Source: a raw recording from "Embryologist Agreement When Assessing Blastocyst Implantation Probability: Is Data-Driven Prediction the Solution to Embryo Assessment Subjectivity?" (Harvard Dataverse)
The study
The deposit's spreadsheets show that embryologists and a model graded these videos for implantation probability. Each video follows one human IVF embryo. There are no treatment or control groups, and the captions give no grades or outcomes.

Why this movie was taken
It is one recording of the collection, made for embryo assessment and not chosen for a particular event, so it may be uneventful. One living embryo lies in a round microwell of a time-lapse incubator (EmbryoScope-type, inferred); the large ring is the well wall. Grey is label-free transmitted light at one focal plane; there is no fluorescent marker. 473 frames, about 15.1 min apart with slightly uneven spacing, run from 0.8 to 119.5 h on the instrument's clock (frame 100 = 26.0 h, 200 = 51.0 h, 300 = 76.0 h, 400 = 101.1 h). Clock zero is inferred to be insemination. Pixel size, insemination method and culture conditions are unknown; no stimulus is recorded. The compressed source was shrunk from 500 to 360 px, with corner labels blanked, one fixed linear contrast and no registration. Abrupt whole-field changes of position, focus or brightness are probably from the instrument or dish handling. Structures outside the focal plane may be missed.

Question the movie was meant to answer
What does this embryo do over the recorded period, when do visible changes occur, and what could an observer use to grade it?

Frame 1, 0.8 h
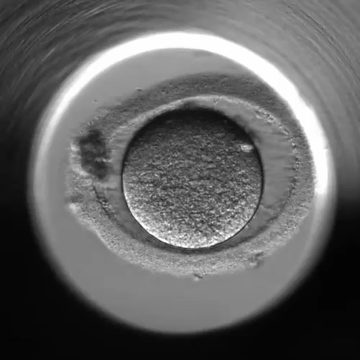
The subject is a single human egg, less than an hour past presumed insemination, and the cell should now be leaving its metaphase II arrest. In human eggs generally, the fertilizing sperm delivers PLCζ, calcium oscillations follow, the second polar body is extruded, and two pronuclei form over several hours. Cleavage then runs on maternal stores until the embryonic genome takes over around the 4- to 8-cell stage, before compaction and blastocyst formation. The movie asks how far this embryo follows that sequence, and when, since timing and symmetry are what embryologists grade.

The egg is still one round, smooth-edged cell, with evenly granular cytoplasm packed with organelles and no pronucleus in this plane, as expected so early. A small refractile body overlaps the egg near its edge. It could be a lipid or lipofuscin inclusion, but a first polar body lying above or below the focal plane looks much the same in comparable human eggs, so it is a candidate. Neither maturity nor fertilization can be confirmed here.

The zona pellucida, the glycoprotein coat, is unusually ovoid, leaving wide perivitelline space at both ends of its long axis while the egg itself stays spherical. A dark clump on the zona is probably leftover cumulus or corona cells. The otherwise bare zona would suit stripping for ICSI, but the method is unrecorded.

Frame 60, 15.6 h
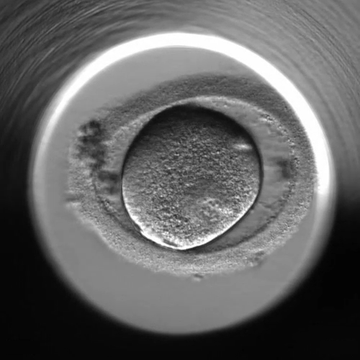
The egg has not divided, but its interior and cortex have lost their uniformity, suggesting activation though not proving it. A rough, refractile patch emerges beneath one side of the cortex at about 8 to 10 h, sharpens by 13 h, then spreads inward beside a smoother zone by 15.6 h. Its timing suits pronuclear formation, in which microtubules move the pronuclei inward and redistribute organelles. However, I cannot resolve two membrane-bound nuclei with nucleoli, so an out-of-focus pronucleus, a smooth-ER cluster or other organelle aggregate all remain possible.

The cortex over this region flattens from about 10 h and stays flattened, and by 15.6 h the adjoining margin is slightly irregular. Actomyosin tension is a likely cause. The small refractile body near the opposite side of the cortex keeps its place, so the egg has not obviously rotated.

No second body appears beside it in the first hours, when a second polar body would be expected, although one could lie out of view. A separate dark, blurred body reaches the outer edge of the zona by 1.3 h, overlies the zona and perivitelline space at about 2 to 4 h, then drifts back across the zona and along it. Passing over the coat so freely, it is more probably a loose corona cell or debris outside the zona than a polar body. Fertilization remains unconfirmed.

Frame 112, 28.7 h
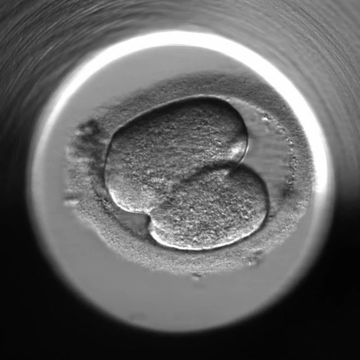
The egg has completed its first cell cycle and become a two-cell embryo. The refractile patch is now better explained as pronuclear material than as a smooth-ER cluster: it moves to the centre by 22 to 24 h as a rounded zone holding small bodies that resemble nucleolar precursors, and it has disappeared by about 26 h. Meanwhile granular organelles withdraw from the cortex, leaving a clearer rim, probably through microtubule and dynein transport. I still cannot count pronuclei, so normal two-pronuclear fertilization is unproven.

The loss of that zone between about 25 and 26 h suggests nuclear envelope breakdown. The granules spread back through the centre and the flattened cortex rounds up, as expected when mitotic entry raises cortical tension.

The cell elongates by 28.2 h, a furrow notches one side by about 28.5 h, and by 28.7 h indentations on both sides define two blastomeres, presumably through an actomyosin ring. Their boundary blurs at one end, so complete separation is uncertain. The upper cell looks larger, though one plane cannot establish true volumes. No obvious fragments appear.

The small refractile body is not inside the egg: the cell margin draws inward past it from about 20 h, and at 28.5 h it hangs in the perivitelline space beside the new furrow. It is therefore better explained as a polar body out of the focal plane than as an inclusion, which would support a mature egg.

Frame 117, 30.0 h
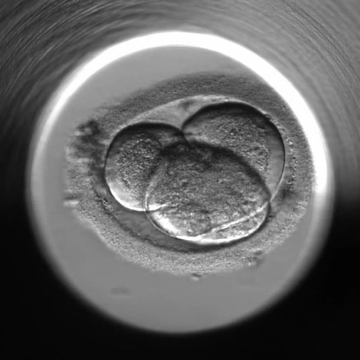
The embryo has gone from two cells to at least three in just over an hour, which points to direct cleavage. The larger upper blastomere is still undivided at 29.2 h. A furrow notches its outer margin by 29.5 h and deepens by 29.7 h, leaving two rounded daughters, while the lower blastomere slides over them. The curved line crossing that lower cell is probably the overlapped margin of a daughter, though a hidden fourth cell remains possible.

Human second cell cycles usually last about 10 to 12 h, so there was probably no time for another round of DNA replication. More likely, one mitosis with a multipolar spindle, perhaps from extra centrosomes, placed successive furrows. My earlier "two-cell embryo" was therefore probably an intermediate of this same division.

Granules cluster inward in both daughters, leaving clearer cortex, consistent with organelles regrouping as mitosis ends. In other studies, direct cleavage is associated with chromosome missegregation and poorer implantation; ploidy is not visible here.

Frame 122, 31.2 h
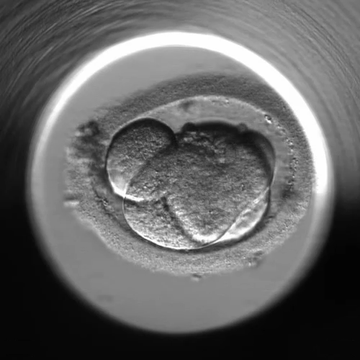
The embryo makes no further clear division; its blastomeres repack from a spread arrangement into a stack. The upper daughter next to the zona sinks steadily across the lower blastomere, which meanwhile shifts and broadens until their top margins nearly coincide. Their overlap explains the large, dark central "cell", so three blastomeres still suffice, although a hidden fourth is not excluded. Cortical tension falling after cytokinesis, weak adhesion and confinement in the ovoid zona probably let them slide. This is too early, and too loose, to be compaction.

In the separate daughter, granules spread back into the previously clear cortex by 31.2 h, probably as mitotic microtubules give way to an interphase array. I cannot identify reformed nuclei.

A clear, creased pocket elongates between the overlapping cells, then breaks up, while small bumps form on the adjoining surface by 31.2 h. Trapped fluid, membrane blebs or early fragments could explain these; only persistent, detached pieces would count as fragmentation for grading.

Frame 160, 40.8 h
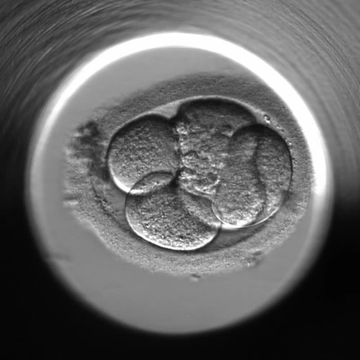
After roughly ten hours of interphase, the embryo has entered another round of cleavage. Its three cells hold their stacked arrangement from 32.7 to 37.5 h. By 39.3 h the two large overlapping blastomeres shift and the one nearest the zona bulges, perhaps the rounding of mitotic entry. By 40.8 h four outlines are clear, and a margin crossing the outermost cell suggests a fifth. The new outlines are smaller than the large blastomeres, which favours division over unmasking of a hidden cell. The separate upper-left daughter looks undivided, so the cycles are probably not fully synchronous. This ordinary cycle length supports the earlier three-way split being one abnormal mitosis.

Small bodies persist and enlarge at the cell junction, and by 40.8 h a cluster lies in the central cleft, so true fragmentation now looks likely. The "clear pocket" becomes a smooth crescent and is better explained as the rim of the overlapped cell than as trapped fluid.

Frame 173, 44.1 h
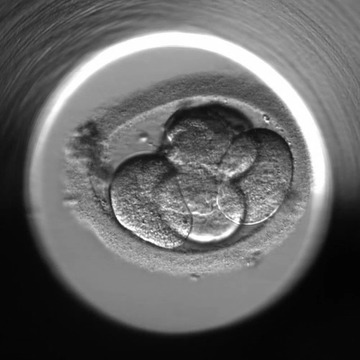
The embryo reaches about six cells as the lagging upper-left blastomere joins the cleavage round. By 41.3 to 41.8 h its neighbours have rounded into four smooth outlines, confirming the suspected fifth cell. The laggard then becomes angular by 42.5 h, its margin ruffles, and by 43.0 h its cytoplasm is moving inward. By 43.6 h one rounded cell lies over the uppermost blastomere and another mass lies centrally, probably its two daughters, although overlap hides the furrow and the count is provisional. That delay of one to two hours supports asynchronous cycles.

The ruffling probably reflects cortical blebbing driven by actomyosin during division. Small pieces pinch from the retreating edge, and some remain free in the emptied perivitelline space at 44.1 h, which supports true fragmentation, though minor in this plane. The older cluster in the cleft becomes less visible after 41.3 h, through resorption or concealment. The lower-left blastomere then slides up into part of the gap, showing that adhesion is still weak.

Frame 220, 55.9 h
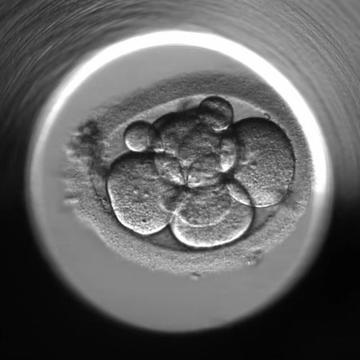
The embryo is splitting into two behaviours: large outer blastomeres hold an interphase while the upper lineage breaks into small pieces. A broad, smooth lobe first spreads into the emptied perivitelline space at about 45 h, then withdraws, and by 46.1 h the upper cells have gathered into a lobed mass edged with blebs. By 48.1 h it is a cluster of rounded bodies of very unequal size. This shows that I underestimated fragmentation as minor, and the six-cell count is no longer secure. Disordered cytokinesis with strong cortical blebbing is probable, perhaps following missegregation at the three-way split; small nucleated cells could be mixed in.

The cluster then changes little from 50.1 to 53.9 h. By 55.9 h it has repacked, with two distinct rounded bodies at its outer edge, and a hidden cell's curved margin has moved beneath the lowest blastomere. Either a late division or simple sliding could explain this.

The three large outer cells show no clear division over this interval. The right-hand one shows an interphase nucleus at about 49 to 51 h: a smooth, rounded, granule-free outline enclosing three or four small nucleolus-like bodies, and such bodies remain visible to 55.9 h. So this cell at least is nucleated and not a large fragment. Unequal cells and marked fragmentation would lower a morphology grade.

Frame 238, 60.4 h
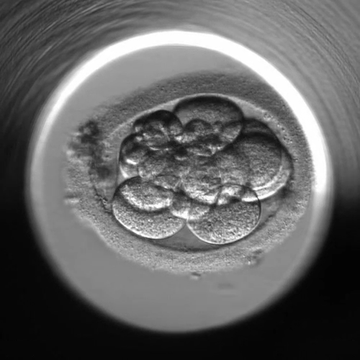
The large outer blastomeres have ended their long interphase and divided one after another. The right-hand cell is intact at 57.9 h but two rounded cells by 58.1 h; the left-hand cell deforms as this happens and is two cells by 58.4 h. The lowest cell probably divides last: it is still full width at 60.2 h but narrower and displaced at 60.4 h, with new outlines beside it, though sliding could contribute. A rounded mass already sitting above it from about 59.6 h comes from the central group, not from this division. The nucleolus-like bodies in the outer cells are no longer clear by 57.4 h, compatible with nuclear envelope breakdown. About 16 to 17 h since the previous round is a longer cycle, as other human embryos show around genome activation, but transcription is not visible here.

The daughters quickly slide over one another, so adhesion remains weak and compaction has not begun. Meanwhile the upper cluster spreads, and a large smooth cell emerges beside the zona by 60.4 h. I therefore overstated the breakup of the upper lineage: it probably retains at least one substantial blastomere among fragments. Roughly eight cells are plausible, but overlap prevents a firm count.

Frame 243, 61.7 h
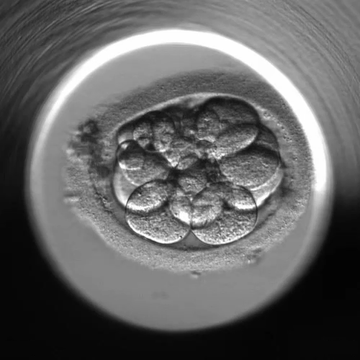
The embryo is finishing this cleavage round in its centre while the cells already divided settle around it. The central mass, still broad at 60.4 h, becomes irregular by 60.7 to 60.9 h, with a patch of small blebs on it, and by 61.4 to 61.7 h smaller bodies occupy its place. A late cytokinesis with strong cortical blebbing is probable, but overlap hides any furrow, and some of these bodies may be anucleate fragments. The round therefore probably did not end with the lowest cell, as I suggested.

An oval outline becomes distinct between the uppermost and right-hand blastomeres by about 61 h. It could be a cell sliding into view, but where two translucent blastomeres overlap they also draw a closed, lens-like outline, so it should not be counted. The upper-left cluster spreads, then resolves into separate rounded bodies. Cells and fragments cannot be reliably separated, so the count stays at roughly eight or more.

Most movement comes before 61.4 h; afterward outlines remain round, with deep clefts, so strong adhesion and compaction have not begun.

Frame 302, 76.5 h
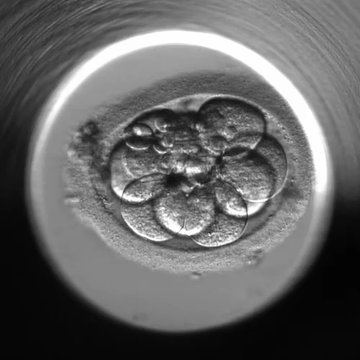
The embryo is holding another long interphase: none of its large outer blastomeres clearly divides in nearly 15 h, and their arrangement barely shifts. That is plausible after a previous cycle of 16 to 17 h, though it does not by itself show healthy progress or arrest. A round outline inside the uppermost blastomere from about 69 to 74 h could be a nucleus or an overlapped fragment.

The oval outline between the uppermost and right-hand blastomeres narrows into a stable lens by 64.2 h, following the edges of those two cells, so it is best explained as their overlap.

Activity is concentrated inside. Small central bodies repack repeatedly. A rounded cell that already overlaps the two lowest blastomeres at about 62 h slides gradually farther across them toward the zona, until its nearly complete circle stands out at about 76 h; this is movement, not a new cell. Boundaries in the upper-left cluster blur at 76.5 h, perhaps through early adhesion, overlap or movement. The outer cells keep sharp, rounded margins, so E-cadherin-dependent compaction, as known from other work, is not established here.

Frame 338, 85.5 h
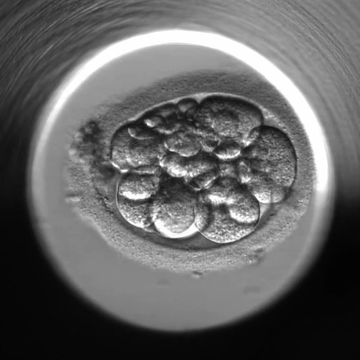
The embryo ends its long quiet phase when one large blastomere apparently divides. Until 82.5 h the outer cells hold their places and only the small central bodies repack. The inner right-hand blastomere is whole at 83.8 h; by 84.0 h it has lost its broad outline, and several smaller rounded bodies occupy its place. Cytokinesis with blebbing or fragmentation is probable, though no furrow is visible and some pieces may be anucleate. If this cell arose at about 58 h, its cycle lasted roughly 26 h, which is slow.

Its neighbours then rearrange. The outer right-hand cell is displaced along the zona by about 84.5 h, and by 85.5 h it has spread broadly against it. The lens beneath the uppermost blastomere has all but gone as those cells slide apart, supporting the overlap explanation. The upper-left boundaries that blurred at 76.5 h are sharp again by 78.0 h, so movement explains them better than early adhesion. Some contacts look flatter at 85.5 h, but deep clefts remain, so compaction is not established.

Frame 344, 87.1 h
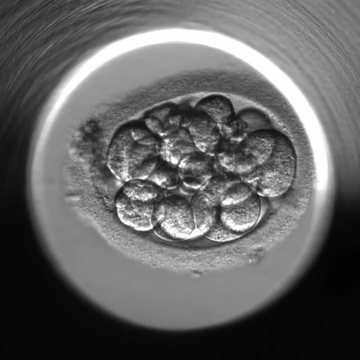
The cleavage round that began with the inner right-hand blastomere now spreads: the uppermost blastomere probably divides too, about 26 h after it emerged beside the zona. The cell is still broad at 85.8 h, then its outline breaks into narrower, elongated masses at 86.1 to 86.3 h. They round up again by 86.8 to 87.1 h as one smaller cell against the zona and at least one beneath it. That sequence suits cytokinesis followed by cortical relaxation, although overlap hides the furrow.

The division looks messy. A smooth body almost free of granules appears where the parent cell withdrew, and a knot of tiny blebs lies beside it by 87.1 h. The pale body is probably cytoplasm without organelles, pinched off as a fragment, though a hidden cell newly exposed is possible.

The lower-left blastomere ruffles and sheds or bears small blebs at 86.3 to 86.6 h and ends smaller, perhaps also dividing. The flatter contacts seen at 85.5 h have not developed into compaction: margins remain round and clefts deep, late for an embryo of this age.

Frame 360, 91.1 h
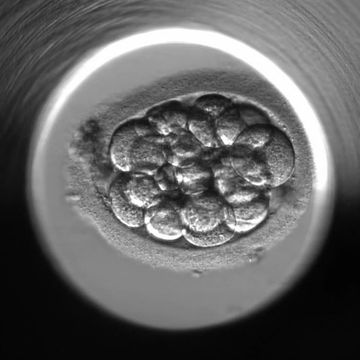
The cleavage round continues through the lower and central cells, then gives way to firmer packing. Between 87.1 and 88.3 h the lowest overlapping blastomeres break into smaller outlines, and the lower-right cell becomes angular with a pale, creased edge. By 89.8 h this group is a row of smooth, rounded cells, so one or more divisions are probable, though sliding contributes and I see no furrow.

The embryo then stays nearly still until 90.3 h. By 91.1 h the broad round cell below the upper cluster has lost its outline, while smaller granular bodies appear in the cluster and centre, suggesting a late, asynchronous division.

An oval cell replaces the knot of blebs by 87.8 h, so that knot was probably a daughter's temporarily blebbing cortex. The pale body persists, favouring an organelle-poor fragment.

The upper cells now meet as wedges along straighter contacts, held since about 88.3 h. Cadherin adhesion may be strengthening, but the scalloped outer margins show that compaction is incomplete at best.

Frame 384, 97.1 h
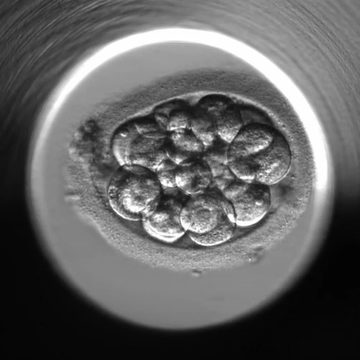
The embryo finishes its cleavage round in the centre and then settles into another quiet, probably interphase, period without compacting. Between 91.1 and 92.1 h the broad inner mass beside the right-hand cell breaks into a pale, creased group of small bodies, probably late division or fragmentation. The outer cells then mostly keep their places, with slow repacking. By 97.1 h a smooth circle stands out inside the lowest overlapping blastomere, perhaps an interphase nucleus, although a vacuole or underlying body is possible.

Small round bodies persist near the edge of the upper-left cell from about 93 h and in the lower-left cell, probably vacuoles or adhering fragments.

The lower-left and right-hand cells round up smoothly, so the "firmer packing" I described at 91.1 h was at most local. The uppermost cells' boundaries blur around 95 to 96 h but are partly distinct again at 97.1 h. In other human embryos compaction is usually well advanced by now; failing adhesion or cell-cycle arrest could explain the delay.

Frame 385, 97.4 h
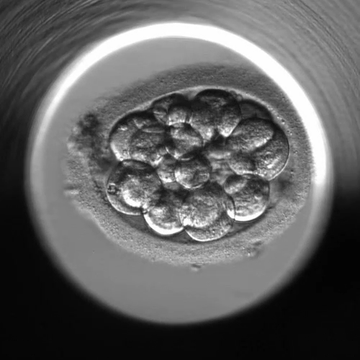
The embryo probably did nothing abrupt in these 15 minutes. The whole well shifts along with it and the focus changes, so most differences show other depths of the same cells. The outer blastomeres keep their order, rounded margins and deep clefts, so the quiet, uncompacted state persists.

The new plane does refine the anatomy. The right-hand "cell", which I described as rounding up smoothly, now looks more like two overlapping blastomeres: the crease already crossing it at 97.1 h reaches the outer margin, where there is a shallow notch. A furrow is possible, but a crease that predates the focus change favours overlap.

The circle inside the lowest overlapping blastomere is no longer visible. Nuclear envelope breakdown before mitosis could do this, but loss of focus is simpler, so its identity as a nucleus remains unproven. Small bodies at the lower-left cell's edge are sharper, compatible with vacuoles or adhering fragments.

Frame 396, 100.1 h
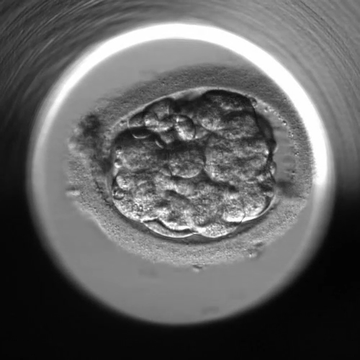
The embryo finally compacts, later than most human embryos do. Its blastomeres are still separate spheres at 97.9 h. The right-hand cells then flatten against one another between 98.4 and 98.9 h and draw back from the zona, leaving small pale bodies and wider perivitelline space. The lower cells follow from about 99.1 h, and by 100.1 h most clefts have filled and the lower and right-hand outlines blur into one granular mass. In other human embryos, rising actomyosin tension at the outer surfaces pulls cells together while cadherin contacts hold them; the inward retreat here fits that.

Compaction is incomplete. Small rounded bodies in the upper-left cluster remain outside the mass, the central cell keeps its outline, and a smooth, clear crescent appears beneath the lower cells from 99.6 h, probably an organelle-poor cell edge or excluded cytoplasm. Elsewhere, excluded cells are often chromosomally abnormal. Failing adhesion or arrest, which I raised at 97.1 h, now looks less likely for most cells.

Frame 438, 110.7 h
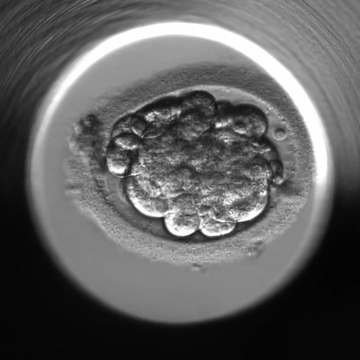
The embryo completes much of its compaction into a morula, then its surface loosens again without forming a visible cavity. The central cell that still had an outline at 100.1 h merges into the right-hand mass by 101.9 h. Two lower lobes hold out until about 106.2 h; at 106.4 h they abruptly draw up from the zona and rearrange, and by 107.2 h they are smaller, creased outlines, through division or inward pulling. By 108.9 h a smooth, rounded mass has drawn away from the lower zona, consistent with cortical tension acting through strengthened cell contacts.

The upper-left cells and fragments do not join; they spread as a chain around the mass, which makes true exclusion more convincing.

By 110.7 h rounded cells bulge at the top, upper right and bottom. Mitotic rounding is plausible, though partial decompaction could look the same. A round inclusion in the upper-right bulge may be a vacuole or nucleus, and a small free body beside the zona is probably a fragment. Many human embryos have a full cavity by now (mean about 107 h in euploid embryos of one series, PMC12652751), so ion-driven fluid pumping is late or not yet effective here.

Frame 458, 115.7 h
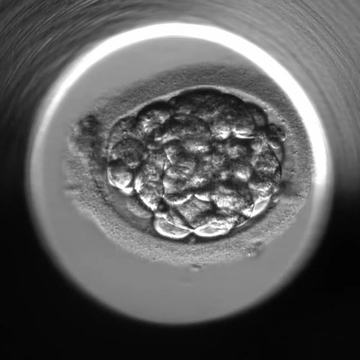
The embryo probably begins to cavitate, late for a human embryo and without yet forming one blastocoel. The loosening at 110.7 h partly reverses first: the notched upper-right bulge joins its neighbour by 112.5 h, then they form a smooth dome. That fits division followed by re-spreading, though recompaction alone could do it.

From 114.0 h, and strongly by 115.0 h, the uniform interior resolves into many small bodies with deep clefts. Smooth, taut arcs appear at the left and right margins, and by 115.7 h a clear, angular pocket lies above the two lowest cells, which have flattened into pale crescents. Outer cells elsewhere pump sodium and draw water inward behind tight junctions; small fluid pockets opening between cells would explain this, and the mass also widens toward the right-hand zona. Vacuoles or renewed decompaction remain possible.

The upper-left cells still look separate. The free body beside the zona is no longer distinct, perhaps hidden by the spreading edge.

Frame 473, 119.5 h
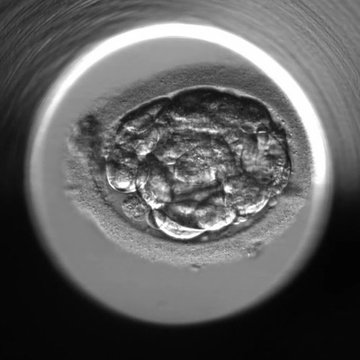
The embryo is very probably cavitating: its fluid space fills, collapses and refills, which vacuoles or simple decompaction explain poorly. The pocket above the lowest cells widens and smooths, and by 117.2 h further clear pockets have opened along the left and right sides, around the cell mass. By 117.5 h the lower and left pockets have nearly gone, the lower cells have crumpled, and the embryo's edge has drawn inward along its lower and left sides together. That simultaneous retreat points to real deflation rather than a cavity sliding out of the plane. Leakage through immature junctions, perhaps with contraction or a division, could cause it. Clear spaces reopen within about half an hour, and by 119.0 to 119.5 h they spread around a rounded central mass, crossed by thin strands that are probably stretched cell contacts. Outer cells flatten into arcs, as an early trophectoderm would.

The central mass could be a forming inner cell mass, but one plane cannot show its fate. A granular cell at the lower left and rounded bodies at the left remain outside, so exclusion persists.

The recording ends with a late, probably early blastocyst, not expanded, its zona still thick. Direct cleavage, fragmentation, delayed compaction and excluded cells would lower its grade; eventual cavitation favours it.

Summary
One human egg became a late, probably early blastocyst, using two linked systems: a cell cycle that divides cytoplasm without growth, and later adhesion, cortical tension and fluid transport that turn loose cells into an epithelium. A refractile body at the egg's edge lay outside the cell once the first furrow formed, and was probably a polar body. A probable pronuclear zone moved to the centre by 22 to 24 h and vanished by about 26 h. The egg then cleaved, reaching at least three cells by 29.7 h, probably through one abnormal mitosis. Further rounds came at about 40 to 44 h, 58 to 62 h and, slowly and asynchronously, 84 to 92 h. The upper lineage fragmented from 44 to 48 h, while at least one large outer cell kept a visible nucleus. Cells stayed rounded and weakly adherent until 98 h. Most then compacted, forming a smooth mass by 108.9 h, probably by actomyosin tension acting through cadherin contacts, while upper-left cells and fragments stayed outside. Clear pockets opened at about 115 h, collapsed between 117.2 and 117.5 h and were reopening by 118 h, probably fluid pumped behind immature junctions.

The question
The movie answers this partly. It clearly shows an undivided egg (0.8 h), unequal, overlapping cells (40.8 h), fragments among large blastomeres (76.5 h), failure to compact by 97.1 h, and a reorganized mass with clear spaces and excluded bodies (119.5 h). An observer could grade the rapid three-way cleavage (28.7 to 29.7 h), asynchrony, unequal cells, fragmentation, late compaction and probable late cavitation. The early faults count against it; reaching cavitation counts for it. Pronuclear number, exact cell counts, ploidy and inner cell mass quality remain unresolved, because cells overlap and only one plane is shown. Implantation cannot be judged, since no outcome is given.

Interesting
1. Cells and fragments stayed outside the compacting mass from 100 h. Exclusion might remove chromosomally abnormal products of the three-way cleavage; in a small series, excluded cells had lost chromosomes as tripolar mitosis would predict (PMC5575028). I am fairly confident of exclusion for some bodies, but its cause is a guess. Sequencing excluded and retained cells separately, with lineage tracking in three dimensions, would test it.

2. The probable cavity collapsed within about 15 minutes near 117.4 h and then refilled. Immature junctions may leak, or contraction or division may break the seal. I am fairly confident of the deflation, because the embryo's lower and left edges retreated together; its cause is unknown. Multi-plane imaging, a dextran permeability assay and junction staining in donated research embryos could distinguish these.

3. The embryo compacted abruptly after a long loose period and a delayed cleavage round, well after the mean morula time of about 84 h in one series of euploid embryos (PMC12652751). Compaction may await a developmental clock, adequate contractility or completed division. The delay is clear; the trigger is unknown. Measuring cortical tension, cadherin localization and nuclear number before and after compaction, then perturbing myosin in research embryos, would help.

